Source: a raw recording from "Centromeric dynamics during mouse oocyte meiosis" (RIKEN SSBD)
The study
The dataset holds confocal time-lapses of mouse oocytes in meiosis, on SUMO, PIAS ligases, Sgo2 and PP2A at centromeres, and on centromeric cohesion.

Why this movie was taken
It is one of several recordings of oocytes expressing a two-tag fusion at kinetochores, either with a Rec8 fragment that is cleavable by its name (this movie) or with a non-cleavable version (nc). The construct here is mEGFP-Rec8f-mCherry-CENP-C. By its name, the Rec8 fragment lies between the two tags and mCherry is next to CENP-C, so the two colours can be compared at the same spots. Left: fluorescence, maximum projection of 5 planes 3.9 µm apart; green is mEGFP and magenta mCherry (probable, as the archive's colour key seems copied from another set), overlap is whitish. Right: transmitted light, middle plane. 165 frames, about 2.03 min apart, 0 to 332.7 min; field 35 µm, 0.138 µm per pixel. The meiotic stage at the start is not recorded. Whole-field jumps are probably re-centring. Images are smoothed with fixed contrast; bleaching is uncorrected, and widely spaced planes may miss spots.

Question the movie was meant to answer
Do the green and magenta signals at kinetochores change relative to each other during meiosis, and if so, when relative to chromosome movements?

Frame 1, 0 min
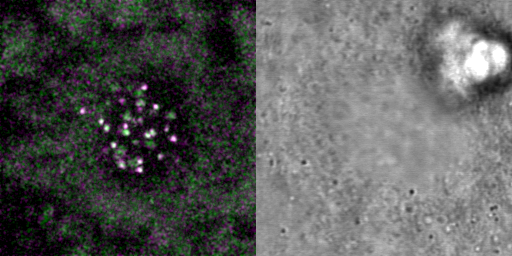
The system is a mouse oocyte carrying a probable separase sensor at its kinetochores. In meiosis I, Rec8 cohesin holds each pair of homologous chromosomes together as a bivalent. It is known from other work that once the bivalents are attached, APC/C destroys securin and cyclin B1, which frees separase to cut arm Rec8 so the homologues part. Sgo2-PP2A keeps pericentromeric Rec8 dephosphorylated and resistant, so sister chromatids stay joined until meiosis II. In this construct CENP-C should anchor the fusion to the kinetochore. Cutting the Rec8 fragment should release mEGFP and leave mCherry behind, so a fall in mEGFP relative to mCherry would report local cleavage.

At present the sensor looks largely intact, because most kinetochores carry both tags. A few are richer in mCherry and some fainter ones in mEGFP, a spread that depth and noise could explain. Twenty bivalents should give 40 sister-kinetochore pairs; roughly 25 to 30 spots are distinguishable, scattered over about 12 µm. They lie within a granule-poor zone with no nuclear outline or nucleolus, so the nuclear envelope has probably broken down and the clear zone is probably the spindle region. This suggests prometaphase I, although a metaphase plate seen end-on is possible. The refractile body nearby is probably an injection oil droplet.

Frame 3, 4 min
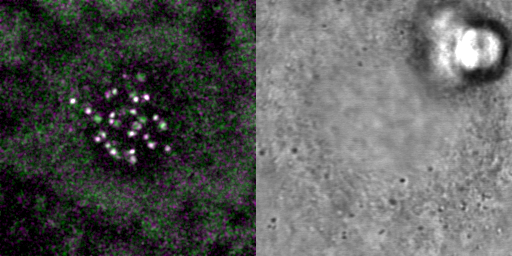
The sensor still looks intact at the kinetochores. Nearly all the clear spots carry mEGFP and mCherry together, and the strongly mCherry-rich kinetochores seen at the start are less evident. That supports reading the early spread as depth and noise, since mEGFP would not be expected to return within minutes to kinetochores where separase had cut the fusion.

The chromosomes have not formed a clear plate or split into two groups. Their kinetochores still occupy a region about 12 to 13 µm across, inside the same granule-poor zone. The pattern at 2 min looks different, but at 4 min about 14 of the 22 brightest kinetochores can be matched to their 0 min places once the shift of the whole group is allowed for, against about 9 expected by chance. The bivalents are therefore partly holding position rather than being reshuffled. Known work shows bivalents being pushed and pulled by microtubules in prometaphase I while attachments are made and corrected, so some jostling is still likely. Slight rotation of the spindle, or kinetochores passing between the widely spaced planes, could explain the odd pattern at 2 min.

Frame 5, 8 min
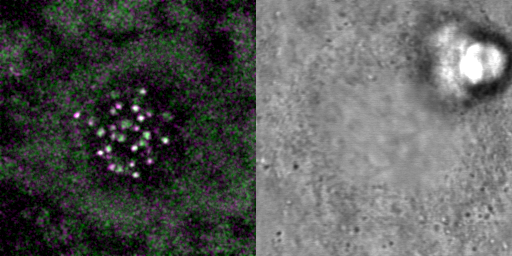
The sensor still gives no sign of separase cutting, and the chromosomes have neither formed a plate nor begun to part. Some kinetochores at the edge of the group look mCherry-rich again, while several fainter ones lean toward mEGFP. This imbalance comes and goes with no lasting shift, so it fits depth and noise better than cleavage.

The kinetochores remain spread over about 12 µm and much of their arrangement persists: about 15 of the 22 brightest at 4 min can be found again at 8 min, where chance would give about 9 or 10. Microtubules probably already restrain many bivalents, leaving room for only small movements. The group moved by about 2 µm in the same direction as the oil droplet, so the oocyte or the field shifted; the spindle did not migrate through the cytoplasm.

Diffuse signal is weaker immediately around the kinetochores than in the cytoplasm farther out. Chromosomes and dense spindle probably leave less room there for unbound fusion protein, although autofluorescence may contribute to the outer haze.

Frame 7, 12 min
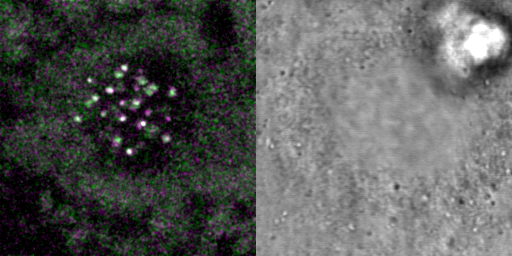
The bivalents remain together in what is probably prometaphase or metaphase I, with no sign that anaphase or separase cutting has begun. Their kinetochores still occupy about 12 to 13 µm inside the granule-poor zone, without a band or two separating sets. The kinetochore pattern at 12 min no longer matches that at 8 min better than chance. Since much of the arrangement held from 0 to 8 min, a slight spindle rotation or different kinetochores falling in the sampled planes is at least as likely as jostling of the bivalents by microtubules. The whole group shifted by about 3 µm along with the oil droplet, so this again reflects movement of the oocyte or field.

Most bright kinetochores still carry both mEGFP and mCherry. A few look rich in one tag, and one near the edge of the group shows the two signals slightly offset. Movement between exposures, if the tags were recorded in turn, or two overlapping kinetochores could cause that offset. Somewhat fewer kinetochores are distinct than at 10 min, but both tags dim or disappear together, which suggests kinetochores lying between planes rather than release of mEGFP by cleavage.

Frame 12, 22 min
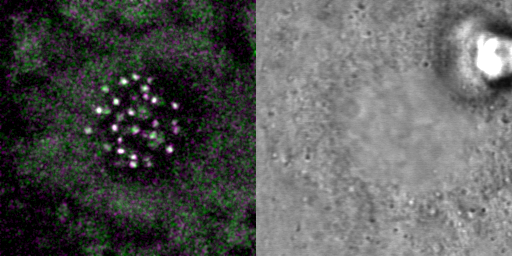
The bivalents hold their relative positions over these 10 minutes more than they reshuffle. After allowing for the shift of the whole group, about 16 of the 22 brightest kinetochores at 18 min match those at 22 min to within about 0.7 µm, and about 18 match between 12 and 14 min, against about 9 by chance. The match between 12 and 22 min is weaker, about 12. The pattern differs at 16 and 20 min and largely returns afterwards. At 20 min the oil droplet also comes into sharp focus, so a passing depth shift probably exposed different kinetochores.

Such stability suggests that microtubules already restrain most bivalents. A metaphase I plate seen end-on, about 12 µm across, becomes more plausible, though slow prometaphase movement remains possible.

Anaphase has not begun. mEGFP persists with mCherry at most bright kinetochores, and more are distinct again than at 12 or 20 min, so the sensor shows no sustained separase cutting.

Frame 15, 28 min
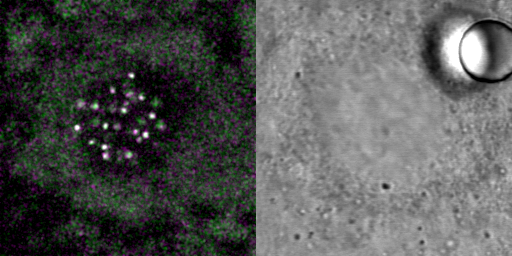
The bivalents remain tethered in a largely stable arrangement, and anaphase has not begun. The clearest evidence is that about 18 of the 22 brightest kinetochores at 22 min reappear in the same relative places at 26 min once the shift of the whole group is allowed for, and about 14 do so at 24 min. At 28 min the set differs and somewhat fewer kinetochores are distinct. The oil droplet is then in sharp focus, as it was at 20 min, so a change of depth probably exposes different kinetochores.

This supports microtubule restraint rather than rapid reshuffling. If this is a metaphase I plate seen end-on, its two layers of homologous kinetochores could be sampled unequally as depth changes, but slow prometaphase is not excluded.

The sensor still gives no sign of sustained separase cutting: bright kinetochores keep both mEGFP and mCherry. Several fainter ones at 24 and 28 min lean toward mEGFP, the opposite of what cleavage should produce, so depth or noise is more likely.

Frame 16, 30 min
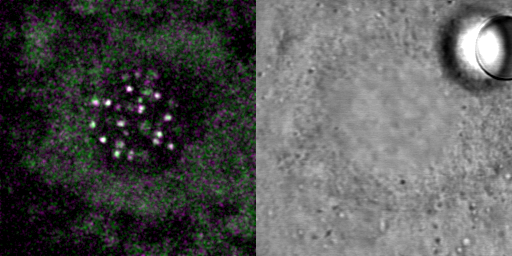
The bivalents stay held in nearly the same arrangement, and anaphase has not begun. The kinetochores, the oil droplet and a dark granule at the edge of the clear zone all moved together by about 2 µm. Once that shared shift is allowed for, roughly a dozen bright kinetochores match their 28 min positions to within about a micrometre. The oocyte or field therefore moved, while microtubules probably kept the chromosomes restrained within the spindle.

Droplet focus changed, yet much of the kinetochore pattern persisted, so the earlier link between sharp droplet focus and a different set of kinetochores now looks too simple. A few did brighten or dim, including one at the group's edge that faded in both tags, so sampling depth may still contribute. An end-on metaphase I plate remains plausible but unproven.

mEGFP remains with mCherry at most bright kinetochores, giving no evidence of separase cleavage.

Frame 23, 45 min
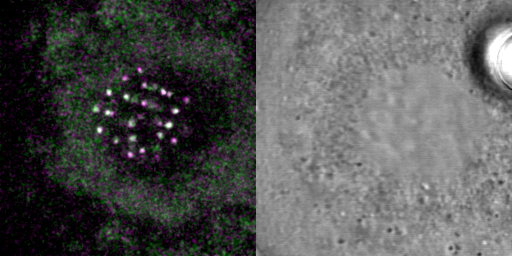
The bivalents remain tethered in probable prometaphase or metaphase I, with no evidence of anaphase. Their kinetochores still span about 12 µm without dividing into two sets. Pairs of time points 2 min apart, such as 34 and 37 min or 41 and 43 min, share several kinetochore positions once the group's shift is allowed for, but the pattern changes between these pairs. This fits restrained chromosomes in a spindle that tilts or is sampled at changing depth; some individual bivalent movement is also possible.

From about 41 min the kinetochores sit off-centre in the granule-poor zone, by about 3 to 4 µm at 45 min, on the side away from the oil droplet. The spindle may have shifted or tilted, but the droplet's changed focus makes a depth change equally plausible.

At 45 min several kinetochores, many near the group's edge, look mCherry-rich. Others keep strong mEGFP, and fainter kinetochores leaned toward mEGFP at 43 min, so separase cutting is not supported unless the imbalance persists.

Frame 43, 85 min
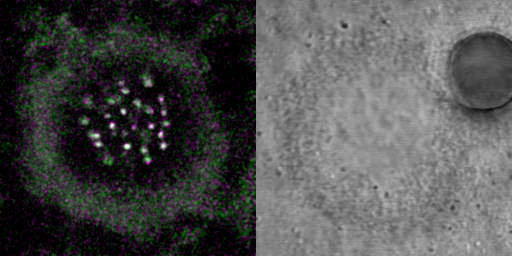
The bivalents are still joined 40 min later, and the separase sensor still looks uncut. Kinetochores span about 12 µm with no sustained separation into two sets. They briefly fell into partial rows at 79 min, but the rows were largely lost by 85 min, so tilt or changing depth is likelier than a formed plate or anaphase.

The mCherry-rich bias at 45 min did not persist. Most bright kinetochores at 85 min carry both tags, and several faint ones lean toward mEGFP, so there is no progressive mEGFP release.

The kinetochores are again near the middle of the granule-poor zone, so their earlier offset was temporary. Refocusing of the oil droplet makes a depth change a good explanation, though spindle movement remains possible. A fuller ring of diffuse signal now coincides with a finely granular band around the zone. In other mouse oocytes, mitochondria gather around the meiosis I spindle; here they may contribute autofluorescence, alongside unbound fusion protein. The changed depth may also have made the ring more apparent.

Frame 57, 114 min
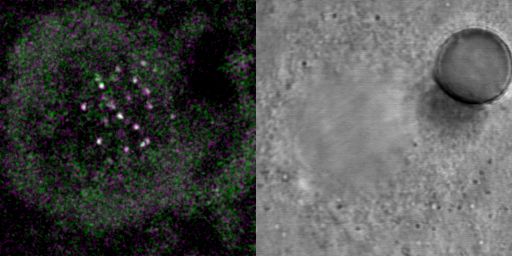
The bivalents still appear joined: their kinetochores occupy about 12 µm at 114 min and have not split into two sets. The pattern is largely shared between 95 and 99 min, so the chromosomes remain restrained, most likely by spindle microtubules.

From 103 min the kinetochores sit off-centre in the granule-poor zone, about 3 to 5 µm toward the oil droplet, and by 110 min fewer are distinct and most are dimmer. The mottled texture inside the zone, possibly chromosomes, has also smoothed out. Together these suggest that the spindle has tilted or moved in depth, leaving many kinetochores between or beyond the sampled planes; bleaching may add to the dimming.

At 110 and 114 min several kinetochores lean toward mCherry, but others retain strong mEGFP and both tags have weakened. A similar bias at 45 min was temporary, so separase cutting is not established; persistence with chromosome separation would strengthen that case.

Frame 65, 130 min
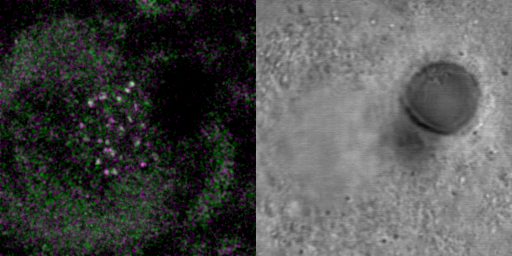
The bivalents still appear joined, but the spindle may be moving relative to its surroundings. The kinetochores stay 4 to 5 µm off-centre in the granule-poor zone, and the distance from their group to the oil droplet falls gradually from about 14 to 11 µm. The offset has lasted since 103 min through several focus changes, so depth alone now explains it less well. In other mouse oocytes, actin moves the meiosis I spindle toward the cortex; here no cortex is visible, and the droplet itself may have moved.

The kinetochores span about 12 µm, with the group at times only 8 to 9 µm across the other way. Loose rows about 5 µm apart at 122 min could be homologous kinetochores seen obliquely, but the rows do not move steadily apart, so anaphase is not shown.

Many kinetochores brightened in both tags at 116 min, so the dimming at 114 min was mainly sampling depth, not bleaching. The brightest kinetochores carried the tags about evenly again from 116 to 124 min and at 128 min, but leaned toward mCherry at 126 and more slightly at 130 min, when both tags were weak. Such an intermittent lean in dim signal is not evidence of separase cleavage.

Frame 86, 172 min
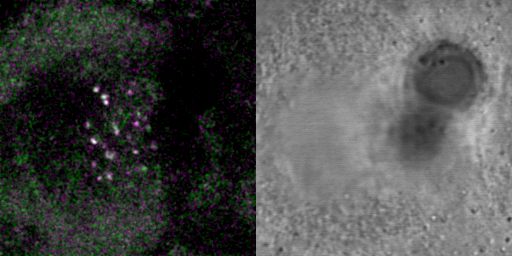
The bivalents remain joined and are probably aligning, or already held, in a metaphase I-like arrangement. At 144, 158 and 172 min the kinetochore group is about 12 µm long and 7 to 8 µm across, with many kinetochores falling into two loose rows about 5 µm apart along much the same axis. Homologous kinetochores pulled toward opposite poles could produce such rows in an obliquely viewed plate. The rows do not move steadily apart, so anaphase has not begun.

The group stays at one side of the granule-poor zone. The empty remainder may be a half-spindle, but microtubules are not labelled. Its distance from the droplet rose from about 11 to nearly 13 µm, while the droplet also shifted relative to the blurred body beside it. The earlier approach to the droplet is therefore poor evidence of spindle migration.

Few kinetochores are distinct at 150 min, but many return by 158 min, fitting changed depth. A modest lean toward mCherry persists from about 152 to 172 min: mEGFP makes up about 45% of the kinetochore signal, against about 50% in the first two hours. Both tags are then at about half their early brightness, so weak signal and uneven depth remain likelier than partial separase cutting, especially as the homologues do not part.

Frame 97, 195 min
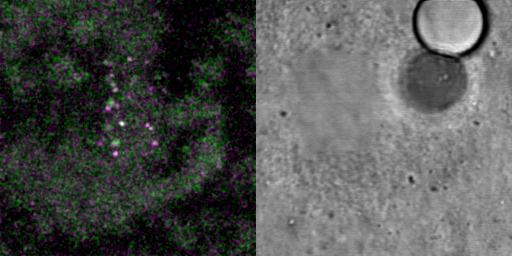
The bivalents still appear joined, and the metaphase I-like arrangement persists. Many kinetochores form two loose rows at 187 min, about 5 µm apart and little wider than at 172 min. At 195 min a similar gap remains, although one row is visible only over part of the group's length of about 12 µm. Balanced microtubule pulling against uncut arm cohesin could hold homologues this way, so anaphase is not shown.

The modest lean toward mCherry continues. It is slight at 191 min, when most bright kinetochores carry both tags, and strongest at 195 min, when nearly half of the brightest lean toward mCherry. Others keep mEGFP, fewer kinetochores are distinct, and both tags are dim, so depth and noise remain likelier than separase cleavage.

Patches of diffuse signal appear beside the kinetochores from 187 min, in the formerly dark part of the zone. Cytoplasm may be entering the projected volume as the spindle tilts or depth changes, which weakens the half-spindle reading. The blurred body now resolves as a probable second oil droplet, and both droplets shift relative to the kinetochores, making them poor landmarks for spindle migration.

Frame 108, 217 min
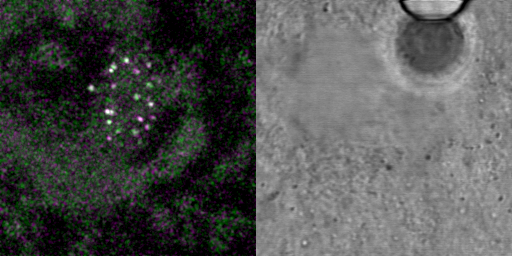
The bivalents remain joined and look held in a metaphase I-like arrangement, with no anaphase onset. Kinetochores still fall into two loose rows at several times, about 5 to 5.5 µm apart from 201 to 217 min, so there is no parting. The small variation could come from slight stretching and relaxation of bivalents under microtubule pulling, or from tilt.

The kinetochore group now lies between two regions poor in diffuse signal, and the granule-poor zone extends beyond it on both sides, most clearly at 199 and 209 min. The zone was roughly round, about 17 µm across, in the first hour and a half, and has become elongated. These regions could be the two half-spindles, excluding unbound fusion protein and organelles around a plate seen obliquely; either the spindle has turned toward a side view or it has lengthened. The earlier one-sided placement may partly have reflected depth and the droplets hiding the far side.

The lean toward mCherry was still present at 201 min but has eased by 217 min, when many bright kinetochores carry both tags and several of the fainter ones lean toward mEGFP. Separase therefore still shows no sustained activity on the sensor.

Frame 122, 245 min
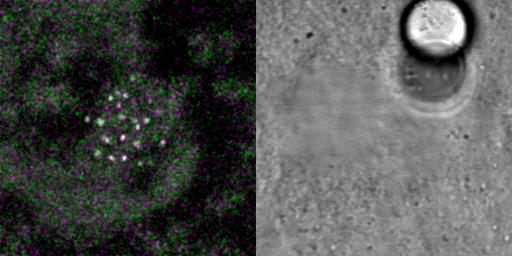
The bivalents remain joined, and their restraint in the spindle is especially clear. Once a shared shift is allowed for, about ten kinetochores at 241 min match their 245 min positions to within roughly half a micrometre. This fits established microtubule attachments opposed by uncut arm cohesin.

The two loose rows are still recognisable at 227 min, about 4 to 5 µm apart, but from 235 min the kinetochores form a broader, rounder group. At 245 min it is about 12 µm long and 10 µm wide, against about 8 to 9 µm wide at 217 min. It fills in rather than dividing, so anaphase is not shown. The spindle has probably tilted toward an end-on view, although changed depth could also mix the two rows. The group stays about 10 µm from the nearer droplet, giving no sign of migration relative to it.

Many kinetochores lean toward mCherry at 221 min, but at 245 min most carry both tags and several favour mEGFP. Lasting separase cleavage of the sensor therefore remains unsupported.

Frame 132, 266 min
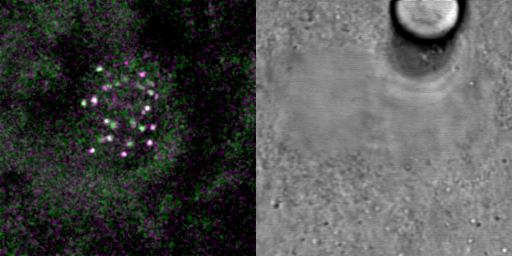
The bivalents remain joined and restrained in the meiosis I spindle, with no anaphase after more than four hours of recording. At 252, 256, 260 and 266 min many kinetochores lie toward opposite sides of the group, about 4.5 to 6 µm apart across a sparser centre, although the centre is more filled at 250 min and partly so at 256 min. The distance rises and falls without trend while droplet focus changes greatly, so the gap is no progressive parting of homologues. The group still spans about 12 µm by 8 to 10 µm.

An obliquely viewed plate can still explain the two sides. A ring is also possible, since the sides partly connect at 252 and 266 min: in other mouse oocytes, prometaphase bivalents form a belt around the spindle.

Many bright kinetochores carry both tags at 250 min. At 266 min several at the edge lean toward mCherry and others toward mEGFP, so separase cleavage still has no lasting signature.

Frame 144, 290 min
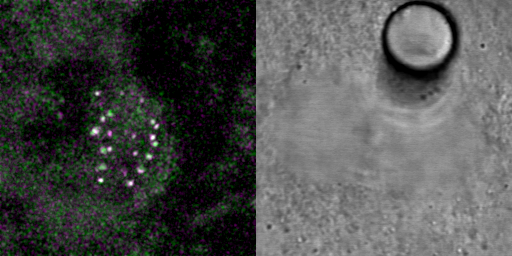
The bivalents remain joined and restrained, with no anaphase onset by 290 min. At 278 and 290 min many kinetochores lie on opposite sides of a sparser centre. At 290 min the sides are about 6 µm apart and the group about 12 µm long, but at 282 and 286 min they are nearer 5 µm. The wider layout appears at 266, 278 and 290 min, when the droplets have similar focus, so sampling depth explains the alternation better than homologues parting.

At 290 min the two sides run across a granule-poor zone about 29 µm long, near its middle. Such a layout fits microtubules pulling homologous kinetochores toward opposite poles against uncut arm cohesin, in a spindle seen roughly from the side. This favours a metaphase I-like plate, though a prometaphase belt remains possible.

Several kinetochores lean toward mCherry at 270 and 286 min, but at 290 min most bright ones carry both tags, so sustained separase cleavage is still unsupported.

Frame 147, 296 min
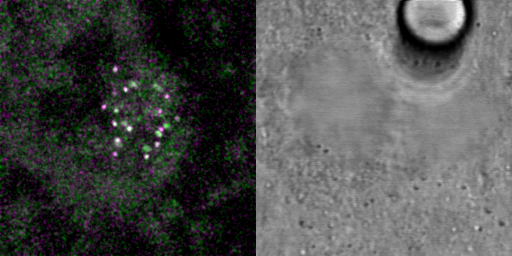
The bivalents remain joined and firmly restrained, with no anaphase by 296 min. After allowing for the group's shift, about ten kinetochores match between 294 and 296 min to within roughly half a micrometre, and much of the 290 min pattern is recognisable too. The two sides stay about 6 µm apart and the group about 12 µm long, so homologues are not parting, as expected if microtubule pulling is balanced by intact arm cohesin.

At 292 min the kinetochores form a more compact, ring-like pattern although droplet focus resembles 290 min, and the two sides return at 294 min despite very different focus. Droplet focus is therefore a poorer guide to kinetochore sampling than the last note implied, though brief tilt or missed planes remain likely.

Three matched kinetochores on one side carry both tags at 294 min but lean toward mCherry at 296 min. Others favour mEGFP, so local separase cutting would need this bias to persist.

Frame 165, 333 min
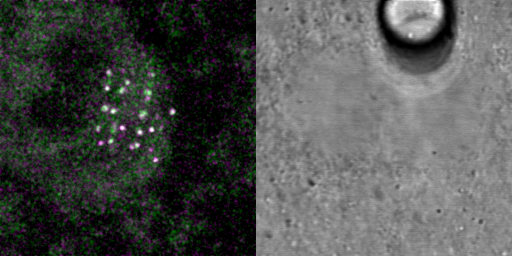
The movie ends with the bivalents still joined and under tension, before any anaphase. The side-on view is at its clearest: at 308, 314 and 331 min several kinetochores face each other across the group's centre, about 5 µm apart, as expected if microtubules pull homologues toward opposite poles against uncut arm cohesin. The two sides are nearer 6 µm apart at 321 min and 5 to 5.5 µm at 331 to 333 min, so no parting is under way. Clear regions lie on both sides of the group, probably the two half-spindles. One kinetochore lies 2 to 4 µm outside the others from about 325 min, and 3 to 4 µm outside at 333 min. Its recurrence at successive times favours a bivalent that is off the plate or tilted over a chance sampling of depth, but does not prove it.

Many kinetochores lean toward mCherry at 321 min, but most bright ones carry both tags at 333 min, so the bias was not lasting separase cleavage. Separase probably stayed inhibited by securin and cyclin B1. Without anaphase, this recording provides only the uncut baseline; by itself it cannot time cleavage or show that the sensor is cleavable.

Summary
In meiosis I, microtubules pull homologous kinetochores toward opposite poles while Rec8 cohesin on the arms resists, so each bivalent stays under tension until APC/C frees separase. Here CENP-C should anchor a separase sensor, and cutting should release mEGFP but leave mCherry. From the first minutes, kinetochores spread over 12 µm in a round granule-poor zone about 17 µm wide, without an obvious plate, yet many kept their relative positions, so their bivalents were probably already restrained by microtubules. From 144 min they fell into two loose rows at many times. By 199 min the clear zone was elongated, later about 28 µm long with the kinetochores in the middle: the spindle had probably turned from an end-on toward a side view, or had lengthened. The rows suggest homologues held apart in a metaphase I-like plate, clearest from 294 min. They averaged 5.2 µm apart, moving only from about 5.0 to 5.4 µm between 140 and 333 min, so no anaphase was seen in 5.5 hours.

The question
This movie answers the question only partly. While the bivalents stayed joined, the balance of tags changed little. mEGFP made up about 50% of the bright kinetochore signal in the first two hours, 45% at 152 to 173 min and 48% from 264 min on. The dip lasted from about 126 to 201 min, not just single moments, but came when both tags were at half their early brightness, so depth and weak signal explain it better than separase cutting; slight cutting is not excluded. The timing relative to chromosome separation cannot be answered here, because no anaphase was recorded. Two other oocytes with this construct, recorded on the same date, supply it: their homologues parted at about 20 and 44 min, and mEGFP fell from about 51% to 34–39% within about 6 min, as the kinetochores moved apart. In one, the two groups went from about 6 to 14 µm apart in 2 min. The sensor is thus lost sharply at anaphase, and this oocyte shows neither change. The percentages are relative, because the tags are displayed at different gains.

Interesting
1. The bivalents stayed joined throughout. Two oocytes with the same construct and recording date entered anaphase within 45 min of their first frame, while this one and another did not in 333 min. The difference could be the starting stage, a checkpoint delay, or damage from the fusion or imaging. The absence of anaphase is certain, its cause unknown. Recording from envelope breakdown, with uninjected controls and a checkpoint (Mps1) inhibitor, would test this.

2. Diffuse fusion signal and fine granules surrounded the spindle region, clearest at 85 and 114 min. In other mouse oocytes mitochondria surround the meiosis I spindle (PMC6959240), and unbound fusion may be excluded from it. The ring is moderately clear, its composition a guess. Mitochondrial and tubulin labels, plus uninjected oocytes for autofluorescence, would help.

3. One kinetochore lay outside the group from about 325 min, by 3 to 4 µm at 333 min. It could mark a misaligned bivalent, which may favour segregation errors, but tilt or incomplete depth sampling could also explain it. Confidence is low. Closely spaced planes with chromosome and Mad2 labels would show its partner and attachment state.

